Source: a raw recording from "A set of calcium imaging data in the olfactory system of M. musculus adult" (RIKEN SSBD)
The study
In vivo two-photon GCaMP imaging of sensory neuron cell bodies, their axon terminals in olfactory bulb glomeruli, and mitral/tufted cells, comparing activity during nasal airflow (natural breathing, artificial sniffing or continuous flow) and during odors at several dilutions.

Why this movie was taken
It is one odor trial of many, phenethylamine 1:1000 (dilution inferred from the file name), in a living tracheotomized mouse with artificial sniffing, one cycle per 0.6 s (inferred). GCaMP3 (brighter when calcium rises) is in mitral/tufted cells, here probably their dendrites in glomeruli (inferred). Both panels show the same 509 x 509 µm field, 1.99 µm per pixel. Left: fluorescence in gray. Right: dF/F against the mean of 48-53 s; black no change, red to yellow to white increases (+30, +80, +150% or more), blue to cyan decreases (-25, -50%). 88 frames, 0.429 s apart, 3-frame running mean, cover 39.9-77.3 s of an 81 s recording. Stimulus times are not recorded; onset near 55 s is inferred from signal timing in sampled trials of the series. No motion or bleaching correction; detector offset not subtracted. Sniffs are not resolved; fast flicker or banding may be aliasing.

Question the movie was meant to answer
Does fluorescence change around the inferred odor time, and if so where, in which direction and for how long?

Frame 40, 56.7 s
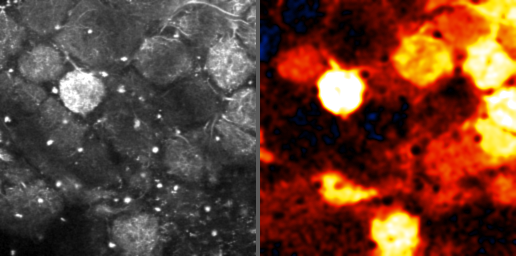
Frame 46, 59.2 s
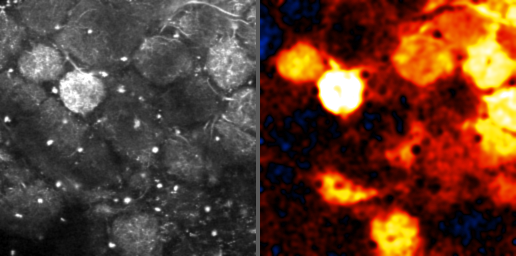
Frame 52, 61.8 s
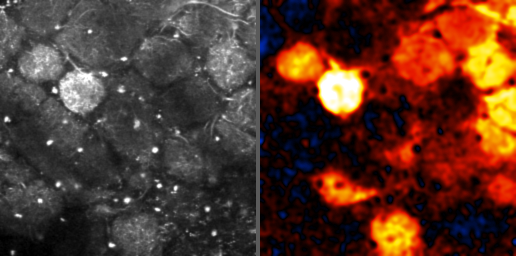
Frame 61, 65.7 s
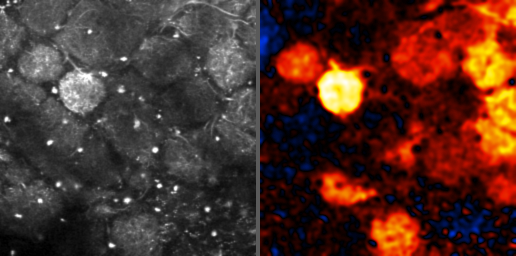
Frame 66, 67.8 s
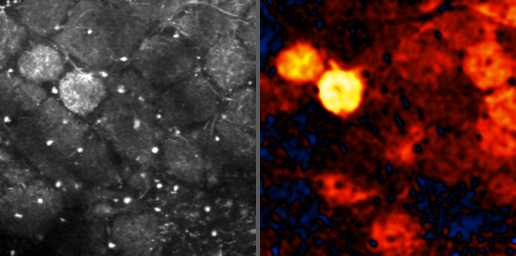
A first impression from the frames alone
Some channels turn on late and turn off late, which receptor sensitivity alone does not predict. Seen: the late neighbor lags the strongest glomerulus and edge group by about two frames, climbs until about 58.4 s, then outlasts the edge group at shutdown (about 50% at 68.7 s, near reference at 72.1 s). The central patch is also faint at 56.7 s, rises later and persists to 68.7 s. Inference: if all receptors saw one concentration curve, a less sensitive channel should start late but stop early, and a sensitive one should start early and stop late. Late at both ends suggests odor reaching and leaving part of the epithelium slowly (a sticky amine held in mucus), slow network drive, or excitation from the strong neighbor. Caution: the neighbor's brief rise at 67.8 s inflates its tail.

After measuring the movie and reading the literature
Some glomeruli start late and stop late
When a mouse smelled phenethylamine, two of ten measured spots in its olfactory bulb switched on about half to just over one second late and switched off about one and a half to three seconds late in all three recordings, for a reason these movies cannot settle.

What cannot be shown comes first. These are mitral/tufted signals from one field, one odor and one dilution, three trials. Imaging of sensory terminals, other dilutions, a less sticky odor or a changed flow is needed to assign a cause, and none was available.

What is seen is solid. Of ten responding regions, two are late at both ends in three of three trials: the round glomerulus beside the strongest one, and a small central patch. The neighbour reaches half height 0.89, 0.64 and 1.24 s after the fast group and loses half its plateau 1.77, 2.28 and 3.23 s after it; the patch lags 0.65, 0.57, 0.51 s and 1.48, 1.72, 1.93 s. A search without hand-drawn regions finds exactly these two patches each time. The strongest glomerulus starts on time and stops late. Late stopping alone is commoner than lateness at both ends, so the two ends are not generally linked.

Averaging did not make it: the display is a 3-frame mean, but smoothing a fast region further moves its half-times by under 0.1 s. Ten of twelve discs at the neighbour's distance from the strong glomerulus stay at 0.02-0.17 in the tail, against 0.45-0.54 on the neighbour itself; one disc is the neighbour, the other partly overlaps it. The brief rise at 67.8 s is missing in trial 2, where the tail remains. A weak on-time region shows that low amplitude does not cause lateness.

Why is inference. One slow filter applied to the fast trace gives lateness at both ends, R2 0.91-0.96, but predicts onset too late and offset too early for both regions in every trial. Slow kinetics plus a lingering tail is therefore the best description, not a demonstrated mechanism. Tails lengthen with file number while the fast group's mean off time does not, which would fit odor build-up, yet baselines do not rise. Excitation by the strong neighbour is unlikely: its peak grows as the neighbour's shrinks, though in the main trial it fits nearly as well as the fast group. Inhibition remains open. The first reader is right that static sensitivity under one shared curve cannot give late-late; sticky odor in mucus is one candidate among several.

The kind is known. PMC8059884 reports slow facilitating rises and prolonged returns after odor offset, differing between glomeruli. What is left as new is the pairing of late start and late stop in the same glomerulus. The probable source paper (Iwata and colleagues 2017, inferred) could not be read, and its Figure S4 likely plots these trials.

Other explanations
(1) Inhibition: onset of N and C delayed by inhibition, release at shutdown lets them persist. For: N peak falls (0.94/0.76/0.64) as S peak rises (2.33/2.45/2.67); N rises by 28 points in main as the fast group shuts off, and S shows a small bump in trials 2 and 3. Against: C grows with S (0.73/1.07/1.22); the N rise is absent in trial 2; lingering drive is needed as well. 0.2, possibly in combination.
(2) Excitation of N by S. For: adjacency; in main, filtered S fits N almost as well as the fast group (R2 0.931 v 0.938), and mean tail residuals are small in trials 2 and 3. Against: R2 falls to 0.873 and 0.753; predicted off lags 3.00/4.04/5.65 s exceed measured 1.77/2.28/3.23; amplitudes move oppositely; C is not adjacent. 0.07.
(3) Static sensitivity with one shared curve: can describe S, not N or C. 0.05.
(4) Indicator slowness or buffering in those dendrites: the same GCaMP3 is fast elsewhere, and N has the highest resting brightness but C does not. 0.05.
(5) Optical bleed, motion, saturation, smoothing or the 67.8 s rise alone: against, checks. 0.03.

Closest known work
Nearest, opened: PMC8059884 (glutamate imaged on mitral/tufted dendrites). Same: glomeruli responding to one odorant differ in slow course, with slow facilitating rises and 'prolonged increases that returned slowly to baseline after odorant offset'; high concentration gives 'recruitment of slowly-increasing responses in weakly-responsive glomeruli'; calcium follows glutamate. Different: passages read do not pair late onset with late offset in one glomerulus and do not concern phenethylamine. Left as new: only that pairing, in 2 of 10 regions of one field.
Other opened: PMC6768483: dorsal-bulb sensory rise times depend on region and odor and need not follow amplitude; no offset pairing in passages read. PMC6056506: phenylethylamine drives TAAR4 (EC50 1.4e-11 M) and TAAR3 dorsal glomeruli; no timing read. PMC3610170: mitral/tufted glomerular dynamics; apparent offset responses linked to sniff bursts in awake mice. PMC3027679: introduction says flow rate affects sorption; passages read do not address paired onset and offset. Not opened: PMC6826284 (opening of abstract only; doubts a match of deposition and receptor map). PMC6674558 (Spors 2006) unavailable.

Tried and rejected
Rejected: bleed from S (twelve discs, halves of N), motion, repeated frames, saturation of N or C, smoothing, low amplitude, and the 67.8 s rise as sole source of the tail. A black-level offset changes nothing, but this is trivial because half-times are unaffected by a constant.
Against my reading: the single filter misses both edges for N and C in 3 of 3 trials; separate onset and offset taus disagree; filtered S nearly ties in main; N's 80% fall is early in main; baselines do not rise across files. Late start and late stop are not generally linked: late-off-only pixels (840/1101/1396) outnumber late-late pixels (595/725/656); S and the low-level tails of L belong there. Pixelwise on/off Spearman of 0.72/0.53/0.55 uses dependent pixels and is only descriptive. Two weak regions (P, Q, at most about 0.25) were too faint for on/off timing and are not in the ten. Tail exponentials were unstable and not used.

